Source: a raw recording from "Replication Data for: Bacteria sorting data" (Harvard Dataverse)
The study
DLD is a microfluidic pillar array that sorts particles carried by flow according to effective size. Group A Streptococcus was run through device 1. The species is non-motile, so movement is passive. Strain, flow rate and whether the bacteria were alive are not recorded.

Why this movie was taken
It is one of several short clips of passages along pillar rows; other videos show two outlets and an outlet reservoir. The authors cropped it to about two pillar rows, in what is inferred to be the section with the first critical diameter. Large fixed circles are pillars, not cells; small moving objects are inferred to be bacteria or clusters. Flow runs left to right. Top: transmitted light (inferred brightfield; 40X according to the file name). Bottom: the same frames, lightly smoothed, with static background and pillar vibration subtracted; mid-grey is no change, dark and bright are optical contrast, and faint pillar outlines are artefacts. No fluorescent marker or stimulus is recorded. All 67 frames are shown; frame interval, duration and scale are unknown. The source is JPEG-compressed and enlarged 2x. The clip was not chosen for its content and may be uneventful.

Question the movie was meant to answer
What path does an object carried by the flow take relative to the pillars and the gaps between rows, and do its shape or orientation change on the way?

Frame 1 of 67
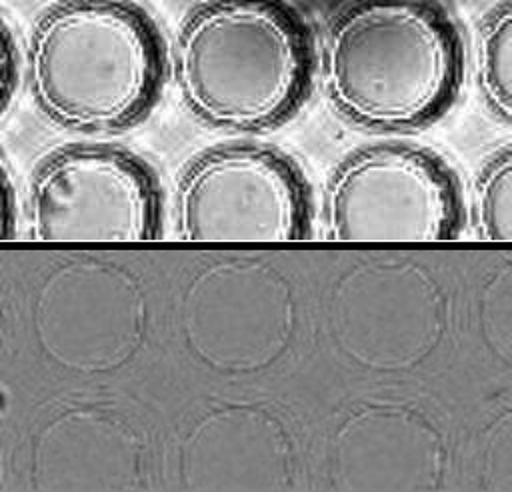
Group A Streptococcus is a non-motile, roughly spherical bacterium about a micrometre across. In other work, its cells divide along successive parallel planes, and incomplete separation leaves pairs and chains. Shape therefore varies with how many cells remain joined. In this device flow carries the bacteria between posts, and each row is normally offset slightly from the one before. An object whose effective radius keeps its centre within the stream next to a post zigzags with the flow, while a larger one is bumped sideways at each post and follows the array's tilt. A chain complicates this rule: aligned with the flow it may behave according to its width, but when it tumbles or is pressed against a post its length can count too. The clip can test whether a passing object keeps to one lane, and whether it turns or bends.

At this moment the array is nearly empty. In the background-subtracted view, one compact, dark object sits at the upstream edge, in the lane between the two pillar rows, and a fainter, slanted streak lies in the same lane far downstream. Both are probably bacteria or small clusters, but individual cocci are not resolved, and one frame cannot show their motion or viability. A speck beside the third upper pillar is absent after subtraction, so it is probably stuck.

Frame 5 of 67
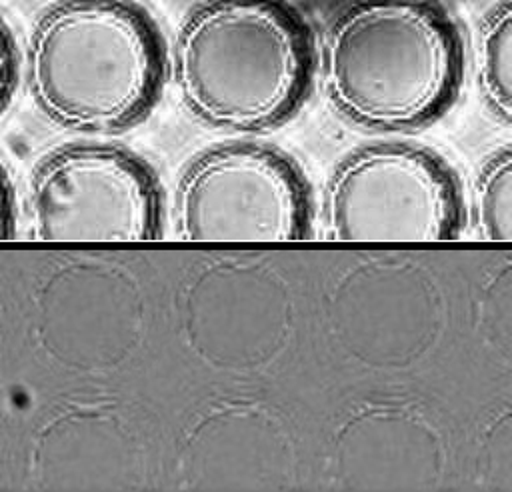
The flow is carrying the compact object into the widening between four pillars, probably a short piece of streptococcal chain or a small clump swept along passively. It has moved downstream by about its own length in four frames, in short, steady steps with almost no sideways drift. It travels on the lower-pillar side of the lane, so the stream it is in should soon lift it over the shoulder of the first lower pillar, where its size begins to matter.

Now fully in view, the object is a slightly oblong body tilted across the flow. It shows no clear rotation or bending; its apparent growth in the first frames is only its entry into view. Separate cocci remain unresolved.

The faint streak far downstream moved on at a similar pace and left the field, confirming that it was drifting material, though not necessarily a bacterium. The speck beside the third upper pillar has not moved, which supports its being stuck.

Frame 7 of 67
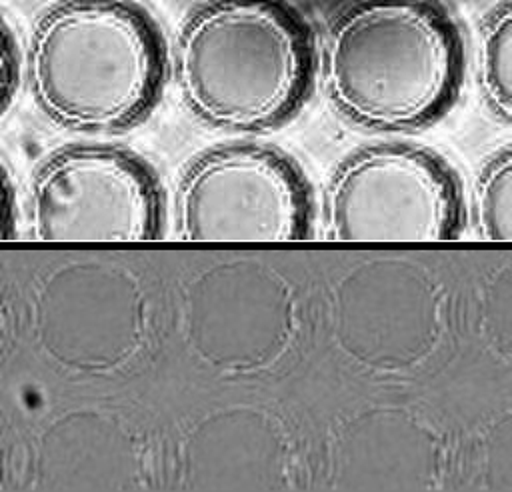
The flow keeps carrying the probable streptococcal cluster downstream to the shoulder of the first lower pillar, where the lane starts to narrow. It advances by about half its own length over two frames, in nearly equal steps, with almost no sideways drift, so it has not yet been lifted over the pillar or visibly slowed by it.

The cluster also keeps its tilt, with its leading end toward the lower pillar. It looks slightly more oblong now, but the difference is too close to the blur to count as turning or stretching. That fits a short, compact group of joined cocci moving as one unit, though a clump or debris could look the same.

The next stretch is more telling. Fluid should move faster mid-gap than beside the pillar, so shear could push the cluster's upper, trailing end forward, while the narrowing stream tends to align a long body with the flow. Neither effect is visible yet.

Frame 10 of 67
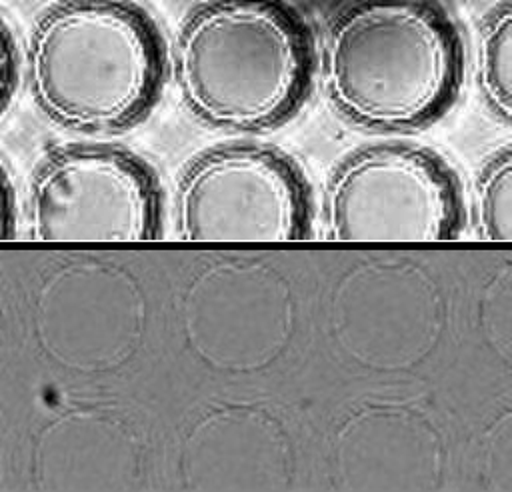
The stream is now beginning to lift the probable streptococcal cluster over the upstream shoulder of the first lower pillar. It has moved downstream by a little less than its own length in three nearly equal steps, while rising slightly toward mid-lane. The rise is gradual and forward motion does not slow, so the cluster seems to be following the curved streamlines, with no sign of catching on the pillar. That does not yet show a size-dependent bump, since a small particle would also ride up here.

The cluster's long axis now stands more nearly across the flow, as if its upper, trailing end has caught up. Shear from faster mid-gap fluid would turn it this way, but the change is small and the pillar's optical fringes overlap its edge, so rotation is only tentative.

Two much fainter specks farther down the lane also seem to drift downstream; they could be out-of-focus single cocci or debris.

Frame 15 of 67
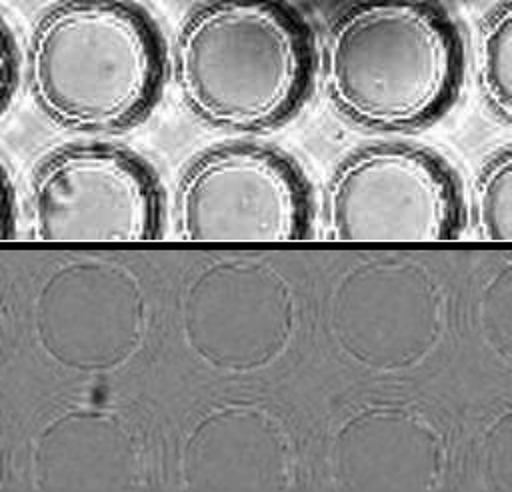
The flow has carried the probable streptococcal cluster over the crest of the first lower pillar, through the narrowest part of the lane. Its steps lengthen as it enters the constriction, as expected where the same fluid must pass through less space. It stays nearly level, slightly on the lower-pillar side of mid-gap, without stalling. Whether the pillar bumped it sideways will show only downstream, when it either keeps its lane or sinks behind the post.

The cluster also turns more convincingly now. Its upper end, which trailed at first, draws level and then leans slightly ahead, so the body passes the crest nearly upright. Faster fluid toward mid-gap probably pushes that end forward, outweighing any tendency of the narrowing stream to align it lengthwise. It looks fainter and its upper end blurs, which could be tilting out of focus or pillar fringes, so bending cannot be claimed.

The fainter specks continue downstream more slowly, perhaps because they sit in wider or near-wall fluid.

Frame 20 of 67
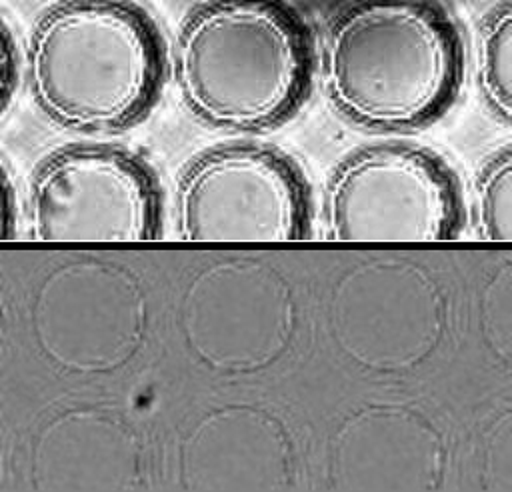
The flow is now carrying the probable streptococcal cluster off the crest of the first lower pillar and around its downstream shoulder. Its steps shorten by about a third as the lane widens and the stream slows, the reverse of the speed-up on the way in. It stays level at first, then sinks slightly toward the lower-pillar side. It is still in the lane between the rows, and this small dip is what diverging streamlines would do to any particle, so it does not yet separate bumping from zigzagging.

The cluster also keeps turning in the same direction: its upper end leans clearly ahead, strengthening the case for rotation by shear. It then looks shorter, darker and more compact, with a faint projection from its upper, leading side. A short chain tipping toward end-on view could look like this, but so could a body coming into focus beyond the pillar's fringes, so folding or real shortening cannot be claimed.

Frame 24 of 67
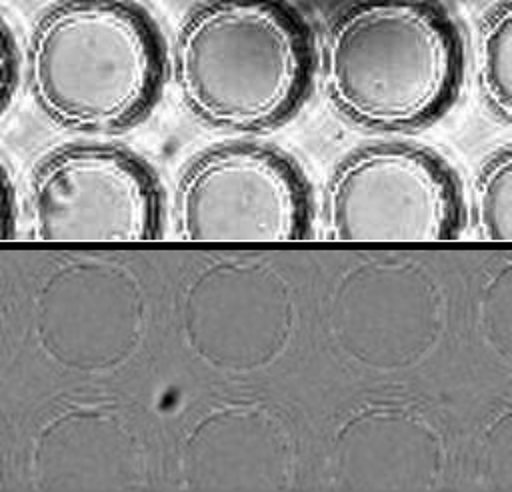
The stream is carrying the probable streptococcal cluster across the widening between four pillars, past the mouth of the gap that separates the first two lower posts. It covers about its own length in four frames, in shorter steps than at the constriction, and stays level instead of continuing the slight dip seen earlier. It has therefore not entered that gap so far. This favours staying in its lane, but it cannot show size-dependent bumping, because only a fraction of the fluid normally leaves through each gap and a small particle outside that fraction would also go straight.

The cluster's rotation has nearly paused, with its upper end still leading at about the same tilt, opposite to the tilt it arrived with. Shear is probably weaker here, away from the post. Its oblong outline returned within one frame, so the earlier compact look was more likely pillar fringes or brief tipping than folding or lasting shortening.

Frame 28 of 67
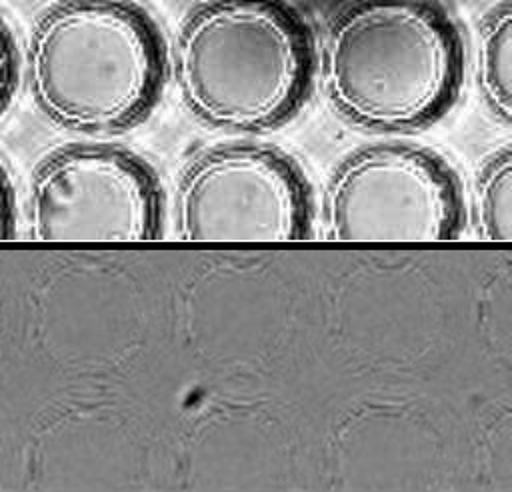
The flow has carried the probable streptococcal cluster past the mouth of the gap between the first two lower pillars and onto the upstream shoulder of the second. It covers about its own length again, nearly level with a very slight rise, and its last step is the longest, as expected where the stream begins to narrow. It has therefore kept its lane past this gap, although a small particle outside the diverted stream could do the same.

The cluster's rotation resumes in the same direction: its long axis swings further toward the flow, with its upper end leading. At the first pillar its opposite tilt set shear against alignment by the narrowing stream; now both should turn it the same way, and the local streamlines slope upward along the shoulder. The cluster also looks slightly slimmer, but blur and pillar fringes prevent claiming stretching, and it shows no bend.

One faint speck farther downstream now drifts at a similar pace.

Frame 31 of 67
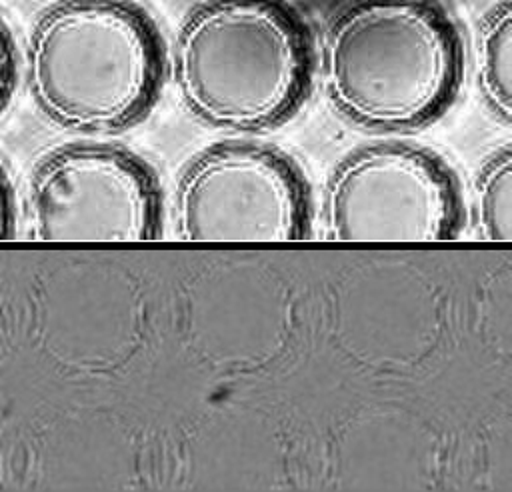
The stream is now drawing the probable streptococcal cluster up the shoulder of the second lower pillar toward the narrowest part of the lane, speeding it up as it goes. Each of its three steps is longer than the last, the final one about half as long again as the first, and it rises slightly toward mid-gap. This repeats the speed-up at the first pillar, with no sign of the cluster sticking to or stalling at the post.

The cluster keeps turning in the same direction, its long axis now lying closer to the flow than across it, upper end leading. Shear and alignment by the narrowing stream probably act together here, so it should meet this pillar more nearly side-on to the post than at the first crest, presenting its width rather than its length.

It fades and blurs again on nearing the crest, as before, which favours pillar fringes over a change in the body. A faint speck, possibly another drifting particle, appears at the upstream edge.

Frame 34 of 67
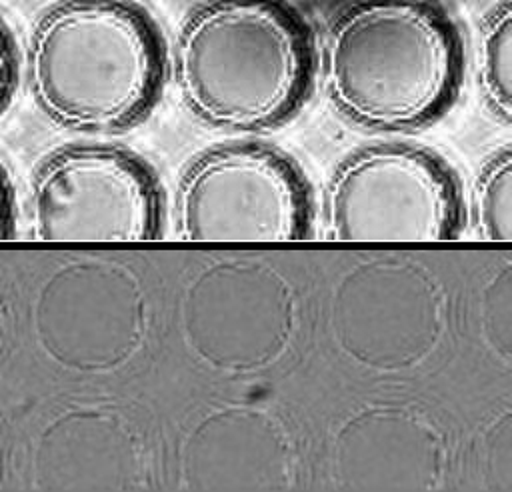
The fastest stretch of the stream has carried the probable streptococcal cluster across the crest of the second lower pillar and just beyond it. It covers about one and a half times its own length in three long, nearly equal steps, so the speed-up has levelled off at the constriction. It stays almost level, slightly to the lower-pillar side of mid-gap, as at the first crest. A second pass at a similar height without a stall argues against sticking, but does not show whether the pillar displaced it.

The cluster's turning has largely paused. It crosses more lengthwise than upright, upper end leading, and a brief flattening midway reverses, so it is within the flicker. An elongated body in shear normally turns slowest near alignment with the flow, which probably explains the contrast with its upright first crossing. No bend is resolved against the pillar fringes.

The faint particle upstream has moved on too, more slowly in the wider part of the lane, which confirms that it is drifting.

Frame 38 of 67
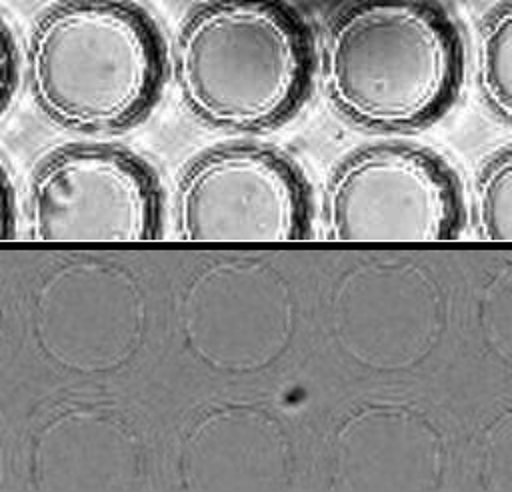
The stream is releasing the probable streptococcal cluster from the second constriction, carrying it around the downstream shoulder of the second lower pillar to the edge of the next gap. It covers roughly one and a half of its lengths in four frames. Its steps are mostly shorter than at the crest, as expected where the lane widens and the same fluid spreads out. It sinks only slightly toward the lower pillar, as it did after the first, so whether it stays in its lane depends on the next gap.

The cluster still leans with its upper end ahead and shows no clear further rotation. It again looks shorter and more compact just past the crest. Because this recurs at the same place after a differently oriented crossing, fringes or focus explain it better than folding, though a brief tip toward end-on remains possible.

The faint upstream particle is being lifted too. It roughly doubles its distance from the upstream edge and rises toward mid-lane over the first lower pillar's shoulder, the same curved path the cluster took there. A second faint particle follows more slowly, closer to the lower posts.

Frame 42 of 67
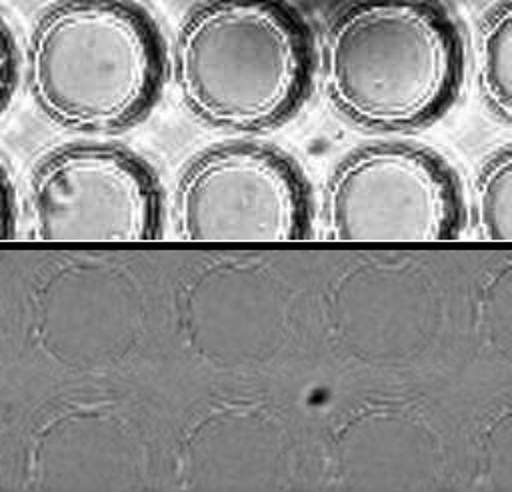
The stream is now carrying the probable streptococcal cluster straight across the mouth of the gap between the second and third lower pillars. It covers about its own length in four short, nearly equal steps, the same pace as at the previous gap, so the slowing from the constriction has levelled off. The cluster sinks only marginally further and has not been drawn between the posts so far. Keeping to its lane past a second gap would fit bumping, but a small particle outside the diverted stream would still do the same.

The cluster holds its tilt, upper end leading, and any turning is within the flicker, probably because shear is weak in this wide region. The compact look past the crest has gone. In open fluid the body is again as large and as dark as it was at the first gap, with its trailing end usually darkest. That recovery supports pillar fringes or a brief tip over any lasting change in its shape. Separate cocci and bending remain unresolved.

The faint upstream particle meanwhile rides over the crest of the first lower pillar.

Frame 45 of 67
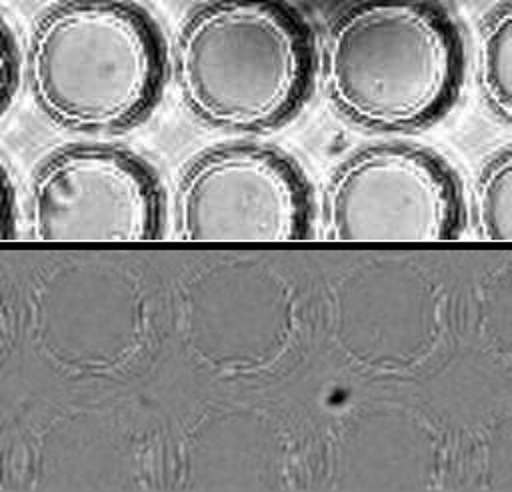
The stream has carried the probable streptococcal cluster past the mouth of the gap between the second and third lower pillars and onto the third pillar's upstream shoulder. It covers a little less than its own length in three nearly equal steps and stays level, so it has kept its lane past a second gap. The strong speed-up seen at the earlier constrictions has not begun.

The cluster now passes just below the stuck speck beside the third upper pillar. The two almost merge in transmitted light, but the cluster neither slows nor swerves, so there is no sign of capture; they may also lie at different depths.

Its upper end still leads at about the same tilt, with no resolved bend. Its size and darkness are those it showed in the first gap, so nothing about the body itself has visibly changed between the two widenings.

The small upstream particle, faintly traceable over the first lower pillar's crest, has now come down its far shoulder to the mouth of the first gap. Others, fainter and nearer the lower posts, are drifting in behind it.

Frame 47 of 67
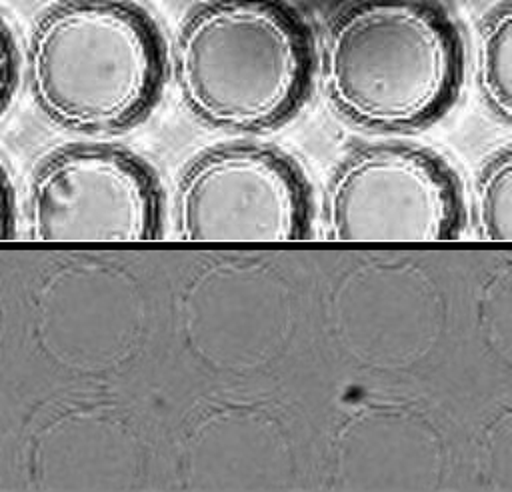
The stream is drawing the probable streptococcal cluster up the shoulder of the third lower pillar toward the next constriction. It covers about two-thirds of its length in two frames, the second step about a third longer than the first, and rises a little toward mid-lane, so the speed-up appears to have begun. The same lift came before the earlier crests, as curved streamlines would produce.

The cluster has now cleared the stuck speck, which stays in place beside the third upper pillar; neither visibly disturbed the other. The cluster's upper end still leads. It looks more lengthwise in the latest frame, but this is too brief to call renewed turning, and no bend is resolved. It also begins to fade and blur near the crest, so pillar fringes probably contribute here.

The faint small particle keeps pace in the widening past the first lower pillar. If it too crosses that gap without entering it, lane-keeping there will say little about size.

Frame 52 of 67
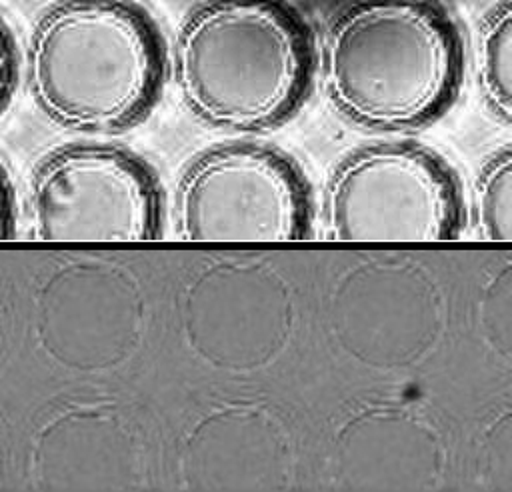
The stream has carried the probable streptococcal cluster through the third constriction and just past the crest of the third lower pillar. It covers about two and a half times its length in five frames: its steps grow by nearly half, then level off around the crest. It stays nearly level, so a third pass shows neither sticking nor a visible sideways bump.

The cluster looks briefly more lengthwise near the crest, then tilted again, upper end leading. Flow that stretches on entry and compresses on exit could rock an elongated body this way, but fringes could mimic it and no net turn is established. It fades again over the pillar's fringes, though rather less than at the first two crests; a slightly different focal height is possible.

The fainter particle crosses the mouth of the first gap without entering it and starts up the second lower pillar's shoulder. If it is truly smaller, this lane-keeping over one gap means that passing a gap is weak evidence of size sorting.

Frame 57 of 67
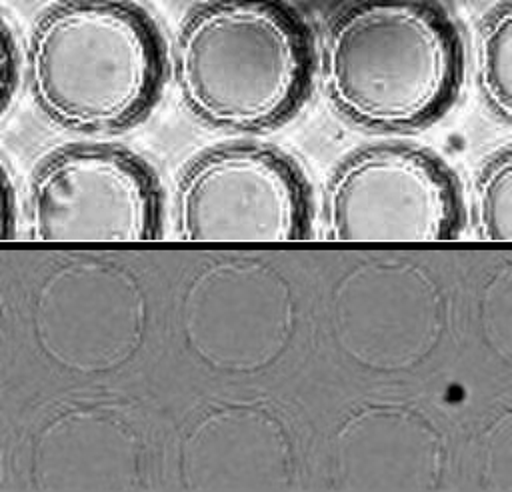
The widening stream is slowing the probable streptococcal cluster as it leaves the third constriction, carrying it around the third lower pillar's downstream shoulder to the mouth of the next gap. It covers about two of its lengths in five frames, and its last step is only about half the first. It dips about half as far as after the earlier crests, then levels, and has not been drawn between the posts so far. That fits keeping its lane, but such a small difference cannot show a bump.

The cluster becomes darker and rounder, so its tilt is now hard to read. Unlike the compact phases after the first two crests, this does not shrink it: its width grows by about a third while its length hardly changes, and its total contrast climbs well above anything seen earlier. A short chain tipping end-on should show a smaller outline, so a move to a different focal height explains this better, although it may also be turning. Folding cannot be claimed.

The fainter particle ahead of the others rides over the second lower pillar's crest, while two more drift near the first gap.

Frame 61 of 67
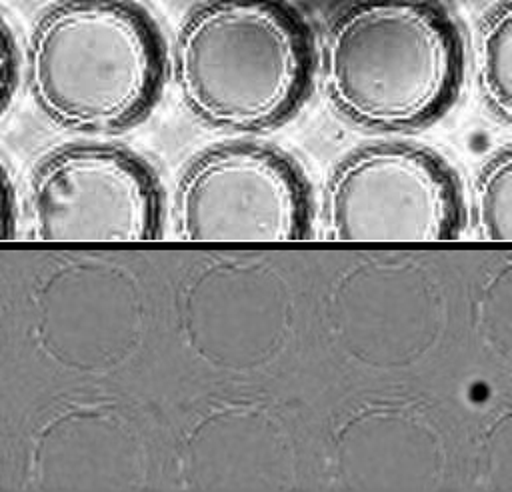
The slow stream in the widening carries the probable streptococcal cluster past the middle of the third gap's mouth, to the edge of the fourth lower pillar. It covers about its own length in four nearly equal steps and stays nearly level, so its slowing has levelled off, as at the earlier gaps. It has again not been drawn between the posts, which still fits bumping without excluding a small particle outside the diverted stream.

The cluster's outline settles: the small projection at its lower, trailing side shrinks away, leaving a round body with a pale halo, and transmitted light agrees. Its contrast is well over half as strong again as at the first two gaps and its outline is about a quarter larger. A change of focal height would produce a larger, darker, haloed body, whereas a short chain simply turned end-on should look smaller. Some turning out of plane may accompany it, but folding of the chain is not shown.

The leading faint particle has meanwhile come over the second lower pillar to the edge of the next gap, after keeping its lane past the first.

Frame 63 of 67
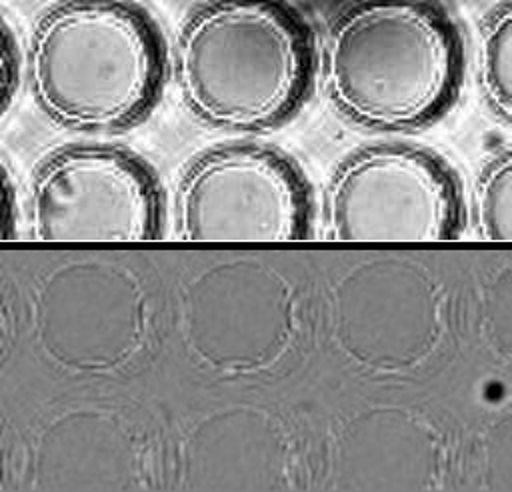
The stream has carried the probable streptococcal cluster past the third gap and onto the upstream shoulder of the fourth lower pillar. It advances by roughly two-thirds of its length in two frames, the second step longer than the first, so it is probably beginning to speed up where the lane narrows. It stays almost level, with a rise too small to separate from blur. It has now kept its lane past three gaps in a row. That is consistent with bumping, but the row offset and the width of the diverted stream are unknown, so a particle following a central streamline could still do the same.

The cluster remains dark, round and broad with a growing pale halo, so the rounder look has outlasted the wide region. A slight oblong outline with the upper end leading may be returning, but it is within the flicker. The enlarged, haloed outline still favours a changed focal height over a chain seen end-on, and no bending is resolved.

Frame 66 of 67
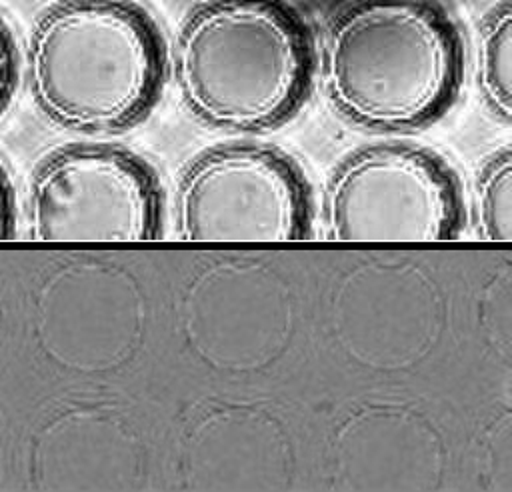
The stream has carried the probable streptococcal cluster out of the field along the fourth lower pillar's upstream shoulder. It stays almost level through two similar steps; a longer one then takes it out, leaving only its pale halo. That fits another speed-up toward a constriction, but no fourth crest is seen.

Over the passage, the cluster kept one lane past three gaps, without sticking or any resolved bump. It also turned: the end that first trailed came to lead, mostly around the first two pillars. It left darker, rounder and broader than it came, which a changed focal height explains better than a chain turned end-on, and bending was never resolved.

Fainter particles drift at the mouths of the first and second gaps, nearer the lower posts. The one at the second gap has already ridden past the first. At the first gap, one that dipped closest to the posts rises again toward the next pillar's shoulder, so neither is drawn in. If they are truly smaller, this again weakens lane-keeping as evidence of size sorting; they could also be out-of-focus debris.

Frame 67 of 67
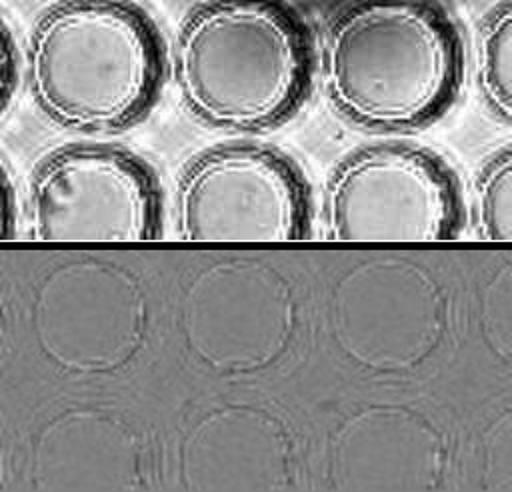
The lane is left with only faint drifting material: the probable streptococcal cluster's last trace, its pale halo beside the fourth lower pillar, is now gone, and nothing comparable has entered behind it. The faint particle at the second gap is past the middle of its mouth and still in the lane, near the lower posts. Its last step is lost in its own blur, so whether it fully clears this gap cannot be told. The faint particle at the first gap is barely visible, but it has edged farther up the second lower pillar's shoulder, so it too has passed a gap without being drawn in. The stuck speck stays beside the third upper pillar after the whole passage, so it is probably adhering to a surface.

The clip therefore ends with one well-followed path, which shows lane-keeping and turning in flow, and with fainter particles keeping to the same lane. Without the row offset, a scale or resolved cocci, it cannot show whether the cluster's size or shape held it in that lane.

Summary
In the pillar array, flow carries non-motile streptococci, and sorting depends on which stream an object's effective size keeps it in (PMC8951003). Flow carried one compact object, probably a short chain or clump of cocci about a sixth of the pillar spacing long, past three lower pillars. Times are frame numbers because the interval is unknown. It entered at frame 1 and passed the crests near frames 14, 33 and 50. It sped up about twofold in each constriction and slowed in each widening, as a passive particle would. It crossed the mouths of three gaps (about frames 20–28, 38–45 and 57–63) without being drawn in, and was gone by frame 66.

Its upper end trailed at frame 5, drew level near 14 and clearly led by 17–20. Shear from faster mid-gap fluid probably drove this. It lay closer to the flow from 31 on, with little net turning through the second gap. From about 57 it looked darker, rounder and broader. Several fainter particles drifted in the same lane; one was followed from frame 31 past the first gap to the second, and another left the first gap's mouth without entering it. A speck beside the third upper pillar stayed put. Viability, growth and individual cocci cannot be read.

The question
Partly answered. The object stayed in one lane between the two rows, slightly toward the lower pillars, passing three gaps without entering them (frames 20–28, 38–45, 57–63). It never stuck, and no clear bump was resolved. Its orientation changed: the trailing end came to lead, best seen across frames 5–31. Its outline went from oblong (21–45) to round (57–63), but it grew broader rather than shorter and its contrast rose by well over half, so a change in focal height is likelier than end-on tipping; a true shape change or bending is not shown. Because fainter, possibly smaller particles also passed gaps without entering, lane-keeping over three pillars does not show that size or shape held it there. Scale, row offset and a size-matched comparison are missing.

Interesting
1. The cluster turned mostly around the first two pillars, then held at about 30–35 degrees to the flow across the second gap. A short chain may linger near flow alignment, which would lower its effective size. In sister clips, one body of similar size kept turning in the same sense by about half a turn per pillar (array_192832_193159-1), while another paused for about one pillar at a similar tilt and then turned on (array_192832_193159-2). The early turn is fairly secure, the cause less so. Test: track chains of known cell number, with fluorescently labelled cells, over many pillars at several flow rates.

2. It looked briefly compact past the first two crests but recovered its size and darkness in the gaps. Only past the third did it stay round, dark and broad. Pillar fringes may explain the first two, and a drift in height the third. Confidence is moderate, since turning out of plane could add to it. Test: fast volumetric or holographic imaging, with rigid beads as controls.

3. From the first gap to the third it lies farther from the lower row by roughly a tenth of its length per pillar, and each pillar takes slightly less time (about 19, 18, then 17 frames), as if it were edging into faster fluid. No such shift appears between the entry and the first gap, or clearly at the crests. Small bumps could accumulate, but changing tilt and focus could shift the apparent centre too, so confidence is low. Test: follow calibrated centroids of single cocci, chains and size-matched beads across many rows, with tracers mapping the flow.

